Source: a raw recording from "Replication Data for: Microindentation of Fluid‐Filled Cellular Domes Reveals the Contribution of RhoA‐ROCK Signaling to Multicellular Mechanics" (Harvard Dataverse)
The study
Some cultured cell monolayers lift off the dish in places and form fluid-filled domes. The authors press such domes with a micro-tensiometer probe to study multicellular mechanics and the role of RhoA-ROCK signalling. Most movies in the deposit are from a separate dextran permeability assay; this one is not.

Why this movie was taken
It belongs to the compression/rupture test, alongside a movie of an indented dome. The authors label this dome 'ruptured'. How and when it was ruptured is not recorded, and it may have been before the first frame. No drug is recorded. It is a live monolayer in top view, one panel. Cell type and species are not stated; a lab sheet in the deposit suggests iPSC-derived choroid-plexus-like epithelium (inferred). Green is a single fluorescence channel, inferred to be fluorescent dextran in the medium; if so, darker areas hold less dye. Only one confocal plane is seen, so height and events above or below it are not shown, and cell outlines are not labelled. There are 74 frames, a time series according to the authors' spreadsheet; frame interval, duration and scale are unknown. The file is a JPEG-compressed 512 x 512 export with contrast unchanged.

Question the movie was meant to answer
Not stated; presumably, how does the green signal in and around a dome labelled 'ruptured' behave over the recording, if it changes at all?

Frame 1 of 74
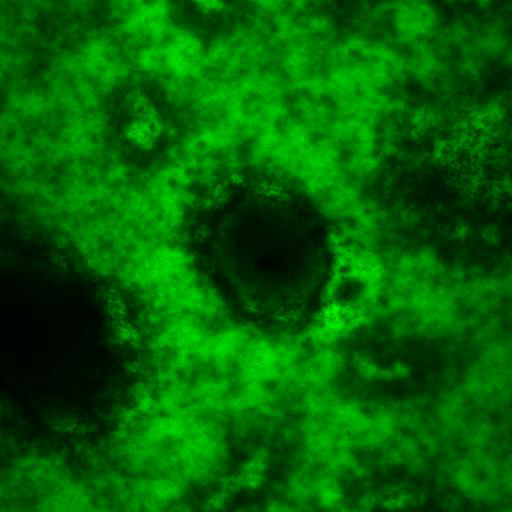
An epithelial sheet has lifted off the dish to form fluid-filled blisters, or domes. In dome-forming epithelia generally, cells pump ions from the apical to the basal side, water follows, and tight junctions keep the trapped fluid from leaking back. Pressure stretches the roof, while actomyosin, tuned by RhoA-ROCK, supplies tension that resists it. If these cells are choroid-plexus-like, the direction of transport may differ in detail. The experiment asks what happens to this sealed, pressurised compartment once its wall has failed.

Here the central dome still holds much less signal than its surroundings. If the signal is dextran in the medium, the interior has not equilibrated with the bath at this plane. A darker, uneven band around it is probably the wall of cells cut by the optical section, and the weak signal inside, fading toward the centre, could be slight dye entry or out-of-focus haze. A larger dark region nearby may be a second dome. The mottled signal between them suggests dye over an uneven cell surface.

No tear is visible. The dome may not yet have ruptured, may have resealed, or may be open above or below this plane; darkness alone cannot prove an intact barrier.

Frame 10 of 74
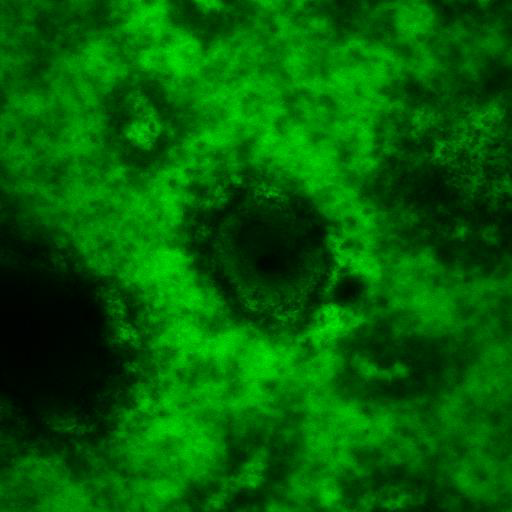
The tissue is changing locally, at the flank of the dome, while the rest of the sheet holds still. Right beside the dome wall, a small patch that excludes the signal darkens abruptly: its core loses about half its signal by frame 6, then changes more slowly as the patch widens. By frame 10 a faint dark extension reaches outward from it, away from the dome. Distant cells and the neighbouring dark region stay put, so a general focus drift is unlikely. If the signal is dextran, something dye-free is displacing dye here. Luminal fluid leaking out through the flank would do this and would spread outward as seen; a swelling cell or a fluid pocket under the sheet remains possible. No opening is visible.

Inside the dome, the signal rises slightly all along the inner margin, most on a stretch of wall to one side of the patch rather than directly facing it, while the centre stays dark. The wall's faint texture also begins to draw inward from all sides. That fits a roof or wall settling as fluid leaves, though slow dye entry is not excluded. The outer margin barely changes, so wholesale collapse is not evident.

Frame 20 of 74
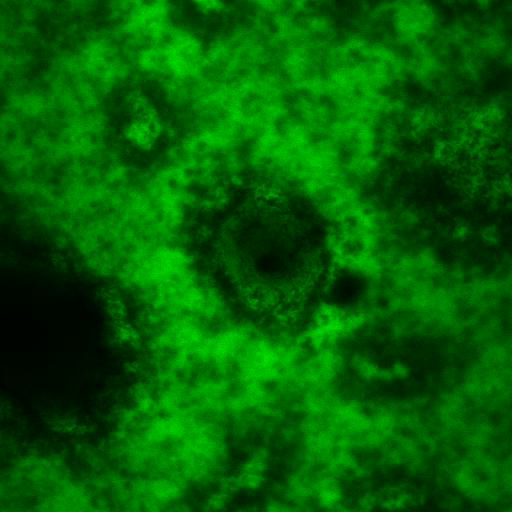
The dome is probably losing fluid outward rather than taking dye in. A faint, soft-edged shadow separates from the small flank pocket at about frame 14 and glides away over the sheet, lying nearly a dome width from the pocket by frame 20. The signal dims as it passes, but the tissue pattern beneath does not move, so this is not a travelling cell of the sheet. If the signal is dextran, a parcel of dye-poor fluid expelled from the dome would look like this; a floating cell or fragment out of focus is the alternative. The pocket also shifts sideways in one step at frame 12, over stationary tissue, as a fluid outlet could but an anchored cell would not readily do. The opening itself is not seen.

The pocket keeps enlarging, now toward the dome wall, with only a thin, dimmer strip between them. Ring-like profiles beside it, probably individual cells, become rounder and clearer. Inside the dome, signal gains around most of the margin, leaving a better-defined dark spot near the centre. Its mottled texture shifts slightly inward as a connected pattern, which suits a contracting wall or roof better than dye mixing in fluid. Slow seepage remains possible.

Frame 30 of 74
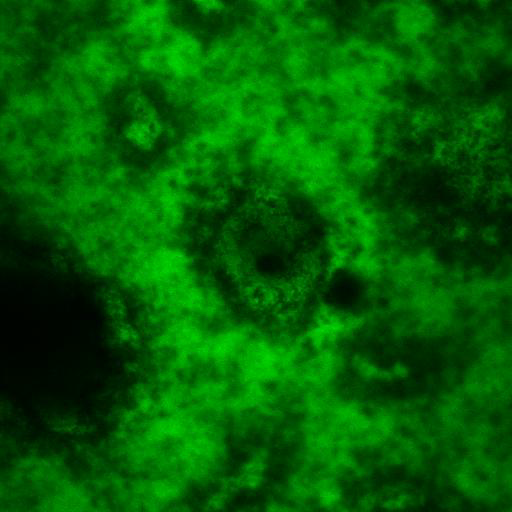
The dome keeps drawing in gradually, with no sudden inflow or collapse. Its interior gains signal, and fine granular texture now surrounds the central dark spot on nearly all sides, including the flank away from the pocket, where it was faint before. The grains hold together as a pattern while creeping inward from every side, so the dye, if this is dextran, is probably lying against or between cells. Freely mixed fluid should look smoother. In MDCK domes, tension in the roof balances luminal pressure, and contraction is attributed to local loss of barrier integrity or weaker fluid pumping [PMC10690596]; a leaking dome that contracts would fit here. The outer margin hardly moves, so the whole base is not shrinking.

The adjacent pocket reaches about its darkest and creeps further toward the dome, while the strip between them narrows and breaks up. The shadow shed earlier keeps moving outward at a steady pace, now more than a dome width from the pocket, and the sheet it crossed partly regains its signal. The nearby ring-like cell profiles lose their clear round form; they shift slightly toward the pocket rather than away, so pulling or a height change suits them better than being squeezed by its growth. No open channel into the dome is visible.

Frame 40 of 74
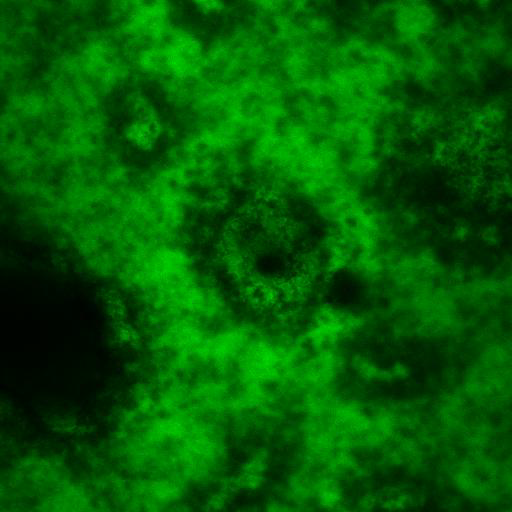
The dome wall and the small pocket beside it now look like one signal-poor zone. The pocket has stopped darkening and its core begins to regain signal from about frame 36, but a dim band extends outward from it across the sheet, away from the dome. At frames 37-39 the pocket and this band swing sideways together while the tissue pattern beneath stays in register. A stream of dye-poor fluid leaving the dome flank would behave this way, swaying with the surrounding medium. An out-of-focus object moving over the sheet cannot be excluded, but a swollen cell anchored in the sheet fits poorly. The earlier shadow travels on, still moving outward like the front of such a stream.

Inside the dome, fine texture extends into the formerly smooth area next to the dark spot, yet the spot itself stays dark. This strengthens the case for a cell surface settling into the plane. It does not rule out a leak: outward flow would itself keep dye from entering the lumen. One ring-like profile on the flank becomes distinct again. The more distant sheet stays still, and no opening is resolved.

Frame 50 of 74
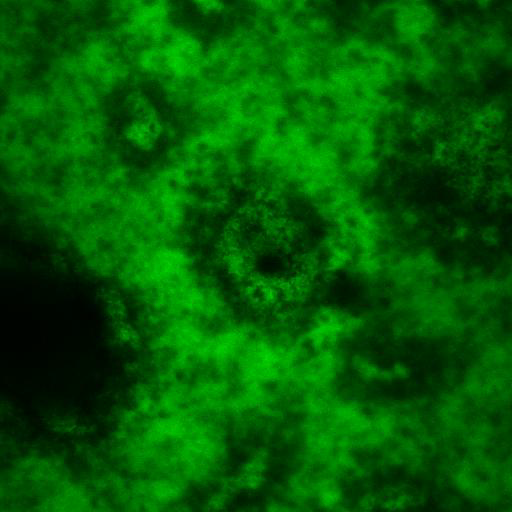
The response inside the dome is slowing, while the pocket beside it changes in character. Its once nearly black core continues to gain signal, and its rim blurs into the dim zone along the dome wall. At the same time the sheet beyond the pocket, on the side away from the dome, keeps losing signal faster than tissue elsewhere, so the disturbance is spreading outward even as its source fades. If the signal is dextran, this fits dye-poor fluid still draining from the flank, with less of it at the outlet as luminal pressure falls. A cell or object slipping out of this plane could explain the fading core, but less easily the lengthening band. The travelling shadow now reaches the limit of the imaged area.

Inside the dome, the granular texture becomes slightly crisper up to the central dark spot, which persists with a clear edge. Its inward creep has nearly stopped. The pattern still favours a cell surface settling near this plane, probably as tension relaxes. The dome's outer margin and the flank's ring-like cell profile hold, so neither wholesale collapse nor a visible tear accompanies this change.

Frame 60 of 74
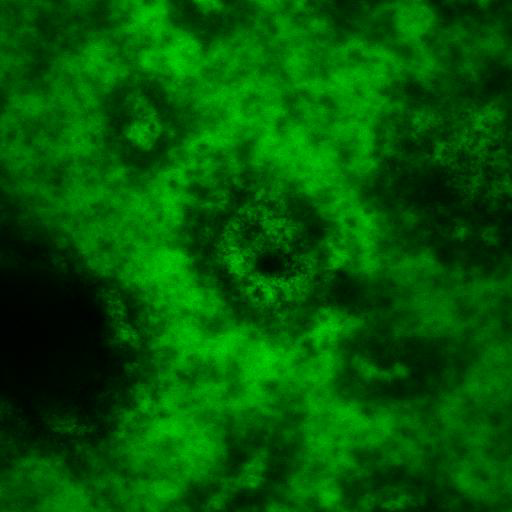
The dome interior is settling, but the flank beside it is not. The pocket's dark core keeps regaining signal and blends into the dim zone along the wall, while the sheet beyond it grows dimmer still, so the band now extends well away from the dome. If the signal is dextran, dye-poor fluid is probably still spreading from a leak on this flank, with dye returning at the outlet as the outflow weakens. A moving out-of-focus object could mimic part of this. No open channel is resolved.

Inside the dome, the granular ring becomes only slightly brighter and crisper, and its grains now stay in nearly the same places around the persistent dark spot. Such fixed texture again suggests dye on or between cells rather than freely mixing fluid. The spot may be a recess, a part of the roof at another height, or a dye-poor remnant of the lumen. The dome's outer margin and most distant tissue hold still, so any further pressure loss is slow or not reflected in the wall at this level.

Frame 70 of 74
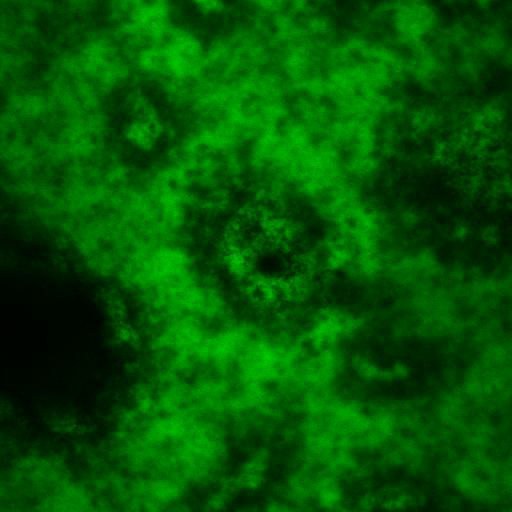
The dome itself has nearly reached a plateau. Its granular ring and central dark spot keep their positions, and the interior gains hardly any signal. The flank has not: the pocket regains signal at least as fast as before and is losing its identity within the dim zone, while the band of weaker signal beyond it persists. The local exchange beside the dome therefore outlasts the visible movement of its wall.

If the signal is dextran, dye is probably returning to the place where dye-poor fluid had displaced it, as expected when outflow from a draining dome weakens. A cell or object moving out of this plane remains possible. The persistent dark spot does not prove a sealed lumen, because outward flow or a covering cell surface would also keep dye away from it. The simplest guess for the roof is that it has relaxed to a new resting shape. The large neighbouring dark region also stays dark, so whatever altered this dome has not visibly spread to it.

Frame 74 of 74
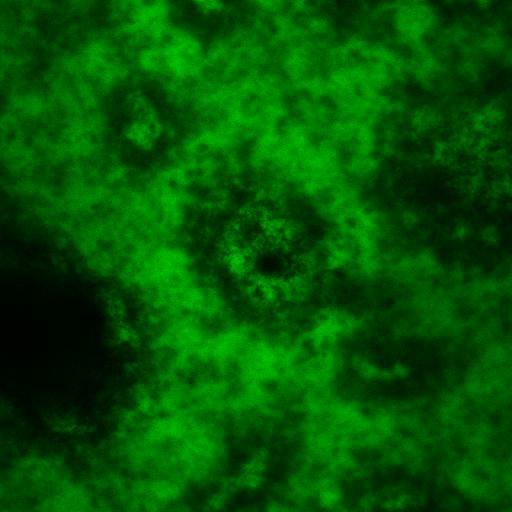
The dome interior shows no clear further change and ends the movie near its plateau, with the granular ring and sharply bounded dark spot in place. The former pocket gains only a trace more signal over these few frames, and the dim band beyond it remains, so the flank has not returned to its starting state. The rest of the sheet and the large dark region are steady.

Over the whole movie, the "ruptured" dome neither floods nor wholly collapses at this level. Its inner texture draws inward by roughly a tenth of the dome's radius and then stops, while a dye-poor patch opens on one flank, sheds a shadow that travels away, trails a swaying band and slowly fades. If the signal is dextran, the best guess is a dome that drains outward through a leak on this flank as its roof settles, with pressure falling as it empties. Outflow would explain why dye does not flood in. The hole itself is never seen, an out-of-focus object could account for part of the flank signal, and rupture may have begun before recording. The movie measures neither tension and pressure nor RhoA-ROCK activity.

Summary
Epithelial domes generally form when cells pump ions, and water follows, into a space sealed by tight junctions. Fluid pressure stretches the cell roof, while actomyosin tension, tuned by RhoA-ROCK, resists it.

At frame 1 this dome's interior holds little signal. A small patch on its flank loses about half its core signal by frame 6 and widens until about frame 30. From it a faint shadow moves away over the sheet at a steady pace, roughly one dome width in 40 frames, and leaves the imaged area near frame 50. A dim band extends outward behind it. Meanwhile the dome interior brightens from its margin, and granular texture surrounds a persistent central dark spot by frame 40. From about frame 36 the flank patch slowly regains signal. The interior is near a plateau after frame 60, but the flank is still changing at frame 70.

The outer boundary and most distant tissue stay put, while the dome's inner texture draws inward by roughly a tenth of its radius. If the signal is dextran, this fits dye-poor fluid draining outward through a leak on the flank while the roof or wall settles into this plane. The opening is not seen, and limited seepage or an out-of-focus object remains possible. Frame interval is unknown, so no rates in real time can be given.

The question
The movie answers the presumed question partly. The signal does change. Inside the dome it rises all round the margin and then nearly stops (frames 1, 20, 40, 60). Beside the dome, the flank patch first loses signal (1 to 30), then recovers (36 to 70), while the sheet beyond it dims more than tissue elsewhere. The surrounding sheet dims by about 15% by frame 74, perhaps through bleaching, so a general brightness increase cannot explain the interior gain. In the companion indented dome the interior shows little net change, although that recording is saturated around the dome, which limits the comparison.

The dome neither floods uniformly nor wholly collapses in this plane. The movie does not resolve the rupture or its timing. The flank patch is the best candidate for a leak site, but one plane cannot prove it, nor separate dye entry from a moving roof or wall.

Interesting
1. The central dark spot is already faintly present at frame 1 and stays in place as texture forms around it. It could be a recess in the roof, a dye-poor remnant of the lumen, or a mark left by the probe. Confidence in its persistence is high, in its cause low. Z-stacks with a membrane label and a record of probe position would test this.

2. The flank patch sends out a travelling shadow and a trailing band, and patch and band swing sideways together at frames 37-39 while the tissue beneath stays still. This behaves like a stream of dye-poor fluid in the medium, probably luminal fluid escaping under pressure; a drifting cell, fragment or probe shadow is the main alternative. The sequence is clear; the cause is moderately certain at best. A second tracer injected into the lumen, imaged in several planes, would test for outflow and locate the hole.

3. The large neighbouring dark region stays dark and steady. If it is a second dome, the two compartments may be hydraulically separate, with little mechanical coupling between them. Confidence is moderate for its stability, low for separation. Puncturing one dome while measuring both heights, with and without ROCK inhibition, would test this.

